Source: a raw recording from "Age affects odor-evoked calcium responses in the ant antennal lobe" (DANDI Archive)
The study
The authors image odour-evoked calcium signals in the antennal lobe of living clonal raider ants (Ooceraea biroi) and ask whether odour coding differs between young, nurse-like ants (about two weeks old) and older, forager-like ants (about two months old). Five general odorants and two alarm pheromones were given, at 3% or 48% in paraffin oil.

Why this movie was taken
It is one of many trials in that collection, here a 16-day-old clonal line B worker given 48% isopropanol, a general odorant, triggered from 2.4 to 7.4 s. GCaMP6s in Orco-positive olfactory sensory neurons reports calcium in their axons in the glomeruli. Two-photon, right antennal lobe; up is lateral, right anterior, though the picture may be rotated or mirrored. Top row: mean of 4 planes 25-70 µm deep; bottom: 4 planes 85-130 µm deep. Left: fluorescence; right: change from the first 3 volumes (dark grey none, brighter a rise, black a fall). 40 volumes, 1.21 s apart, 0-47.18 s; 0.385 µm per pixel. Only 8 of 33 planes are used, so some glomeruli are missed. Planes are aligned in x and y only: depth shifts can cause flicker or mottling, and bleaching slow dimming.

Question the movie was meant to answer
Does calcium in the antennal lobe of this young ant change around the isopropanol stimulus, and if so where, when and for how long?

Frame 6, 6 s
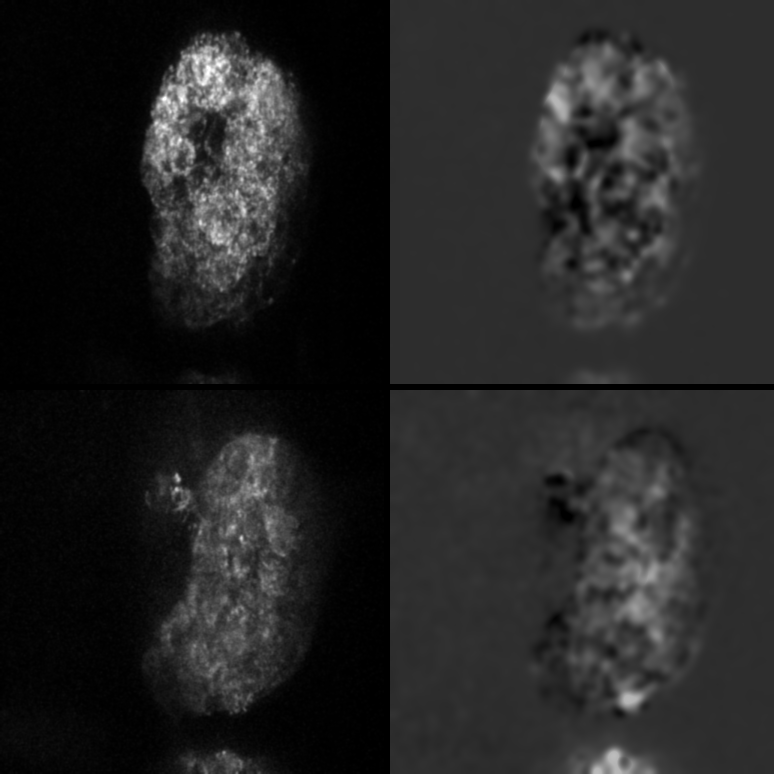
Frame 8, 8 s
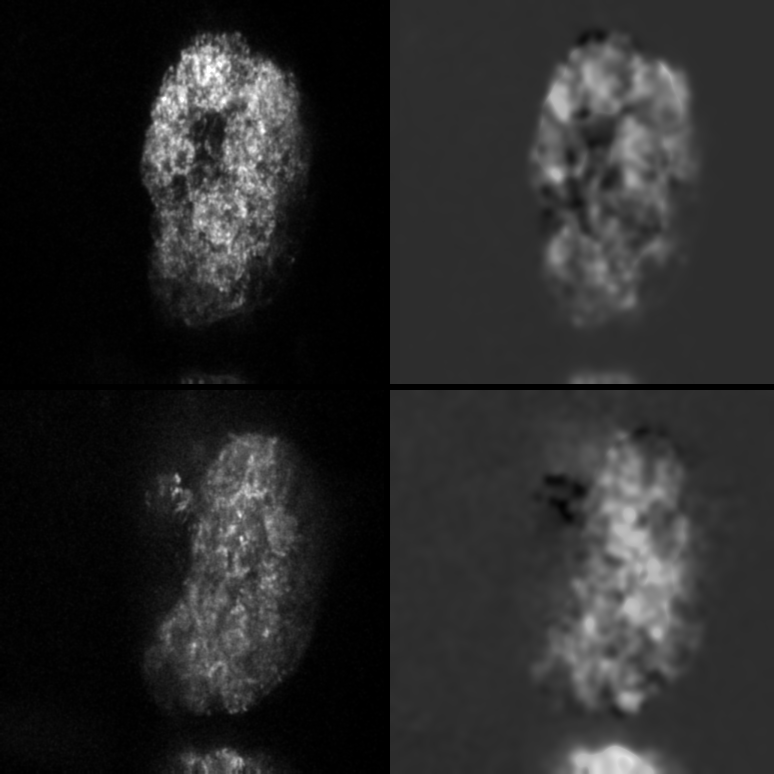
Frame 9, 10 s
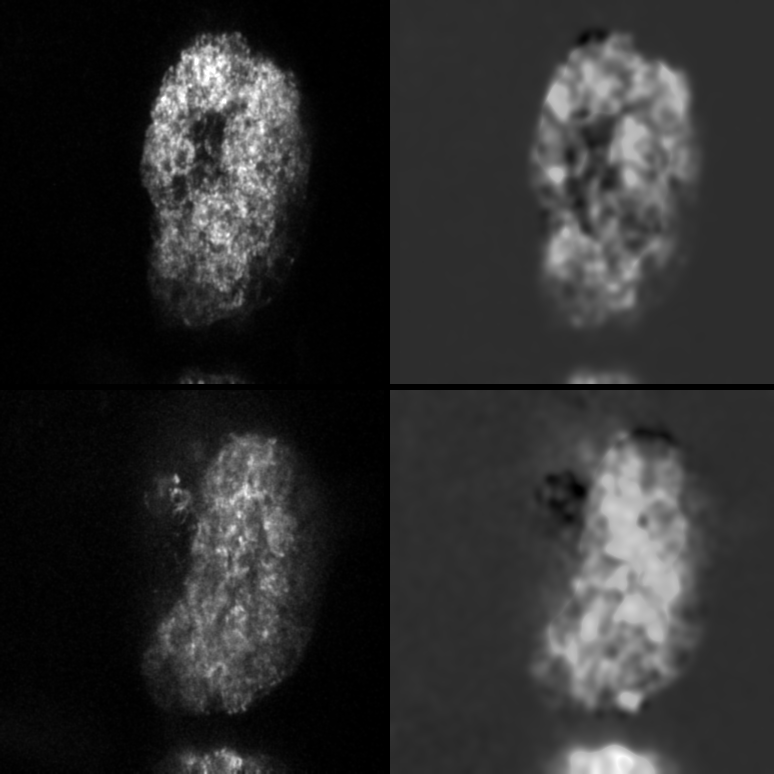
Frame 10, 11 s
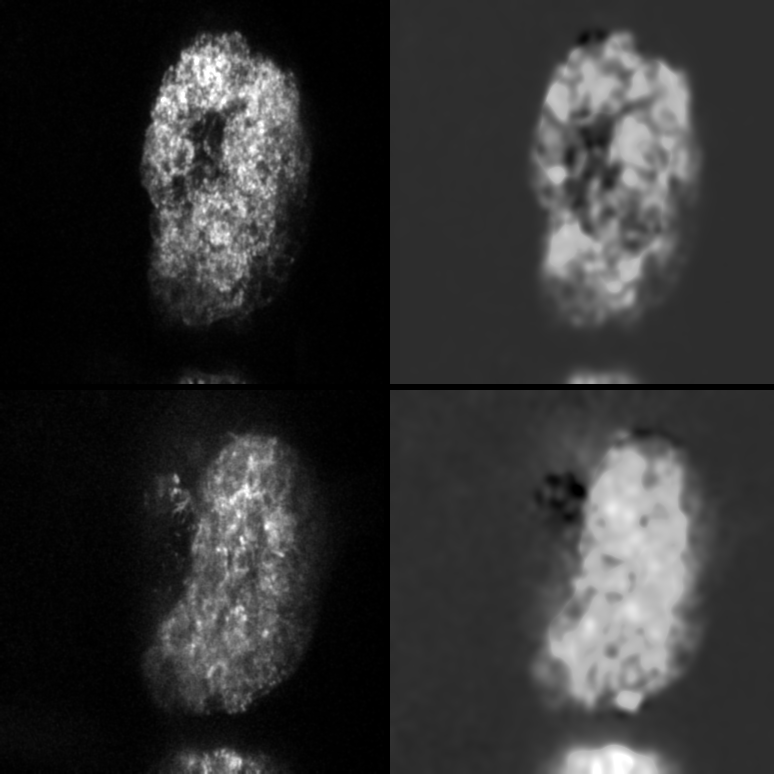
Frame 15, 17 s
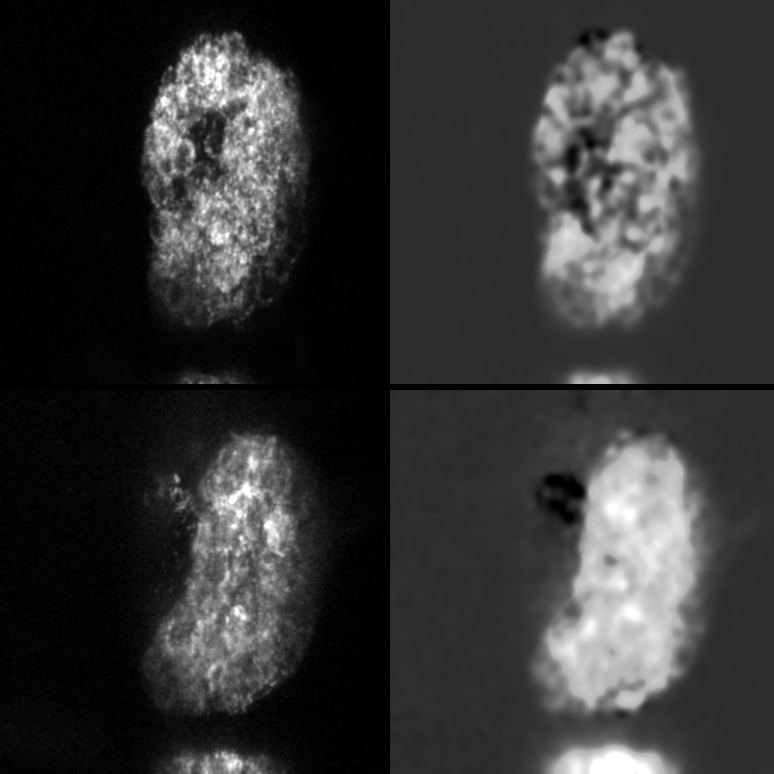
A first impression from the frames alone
Sensory terminals stay loaded with calcium for tens of seconds after a 5 s odour trigger. The frames show the deep lobe's gain rising from about 5 s and still climbing after the nominal trigger end at 7.4 s. It holds near twice rest from about 13 to 24 s and is not fully recovered at 47 s. GCaMP6s decay normally takes only a few seconds, so the indicator alone should not hold the signal this long. Lingering isopropanol, prolonged firing, or slow calcium clearance in the terminals could each explain it; this movie cannot separate them.

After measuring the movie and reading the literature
Ant smell centre stays active after isopropanol pulse
After a five-second puff of strong isopropanol, calcium in a young ant's smell-sensing nerve endings kept climbing for several seconds past the valve's scheduled closing and took tens of seconds to fall, but the same ant recovered faster in another trial, and whether the odour itself lingered was not measured.

Tests that would settle the cause, namely odour measured at the antenna, spikes and paraffin-oil trials, could not be run here. What follows separates the time course, which is seen, from its cause, which is not.

The first reader's observation holds. Deep sensory-axon fluorescence starts rising at about 5-6 s, has reached only 32% of its peak by 8.5 s, peaks at +113% at 16.9 s, stays above 90% of peak until 24.2 s and halves at 37.5 s. All 19 responding deep tiles, of 20, peak after 12 s. Bleaching would lower the signal, and the sum of all 8 planes keeps the late peak, so averaging into two slabs is unlikely to have made it. Depth motion is real, however, and the remaining +18% at the end is not trustworthy.

A deep response outlasting the trigger appears in 4 of 4 isopropanol trials from three ants, and in 0 of 2 trials with ethanol or ethylpyrazine. The late, very slow form appears in 2 of 4: this movie and ant C. The same ant's other trial peaks at 8.5 s and halves at 20.6 s, and has few shallow responses (3 of 17 tiles); ant B halves at 21.8 s.

This bears on "terminals stay loaded". A fixed slow clearance does not explain a rise continuing 8-9 s past the valve, nor the difference between two trials in one ant. A shallow focal region responds on time in this movie, yet halves about 10 s later than in the other isopropanol trial, and this survives shifting the region by 8 px. Continued calcium entry is therefore the likeliest reading for 2 of 4 trials.

How long entry continues is not settled. With an assumed decay of 5 s it lasts to 25 s in the main movie; with 13 s or more, only to about 12-13 s. Decay is slow even in the faster trials (15-19 s fitted), and ethanol also fades slowly once bleaching is divided out. The long tail may thus be mostly ordinary slow decay, which favours part of the first reader's clearance idea.

I favour lingering isopropanol (about 55%), by inference. Prolonged firing or recruitment (about 20%) gives the same order of glomeruli.

The source paper already reports broad isopropanol responses in young ants and uses late windows; its Figure 4 caption suggests related traces. Prolonged sensory-axon calcium is known in flies. What is left is a modest description: lobe-wide duration, variable between trials.

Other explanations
- Prolonged firing or recruitment among antennal neurons after a normal-length pulse (about 20%). For: focal regions respond first and most others later (shallow early/late map correlation 0.38 in main, 0.23 in B, but 0.74 in C). Against: a rising concentration crossing successive thresholds gives the same order. No planar wave across the lobe (R2 0.02 in main; 0.08 in B and 0.15 in C). Untested: spikes.
- Slow calcium clearance or slow indicator as the main cause (about 20%). For: fitted decays of 15-29 s in the four deep traces, slow ethanol decay, and the tail after about 13 s is explained by decay constants of 13 s or more. Against: it does not explain the late rise in 2 of 4 trials or the same-ant difference. Indicator saturation is unlikely to set the plateau because ant C reaches +534%, though baselines differ among ants.
- Depth motion, bleaching or plane averaging as the main cause (about 3%). For: structure shifts and the neighbouring cluster dims by 47%. Against: bleaching only lowers the signal, the 8-plane sum keeps the result, and 4 of 4 isopropanol trials show it.
- Carry-over or a changed state from earlier trials (about 2% alone). Odours were randomised and repeated three times; trial order and gaps were not available.

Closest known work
- PMC11265976 (opened): same dataset and the nearest; broad isopropanol response in young ants is already reported. Left over: lobe-wide duration and its difference between trials.
- PMC5960692 (opened, relevant passages): nearest on mechanism. Fly receptor-neuron axons, 10 s pulses checked with a photoionisation detector; a median 27% classed as prolonged, though most positive responses reached baseline within 20 s. Same: post-odour calcium in sensory axons. Differs: lower concentrations, measured pulse, suction of residual odour, no lobe-wide late rise reported in what I read.
- PMC2841603 (opened, relevant passages): carpenter-ant projection neurons, 1 s odours including alcohols; slow return over seconds and some prolonged tonic responses. Differs: second-order neurons, other dye.
- PMC11449909, PMC12758820 (not opened, search abstracts only): stimulus-duration coding in moth receptor neurons; uncertainty of delivered concentration.
- PMC13733831 (opened, only about 2,000 characters, no match).
The earlier ant imaging paper cited as reference 18 was not found (search 25; one guessed id failed).

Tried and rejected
- Planar travelling wave in the main deep lobe: half-rise times span about 3 s and a plane explains 2%. Not supported at 1.2 s sampling.
- Larger response means longer response: ant B +207% halves at 21.8 s; main +113% halves at 37.5 s. Not supported over 4 trials.
- Late odour arrival as the whole explanation: focal region responds on time.
- My first statement that drive lasts until 17-31 s: narrowed, because decay constants of 13 s or more shorten it to about 12-13 s for the raw deep trace.
- My first statement that every isopropanol trial was broad in both slabs: narrowed, since the same ant's other trial responds in only 3 of 17 shallow tiles but 19 of 22 deep tiles.
- Bottom-edge bright strip, perhaps the opposite lobe: similar time course, but cut by the frame and identity inferred, so not used.
- Deep focal ethanol region: inconsistent traces on moving tissue, not used.
- One script failed at plotting, rerun as a check.

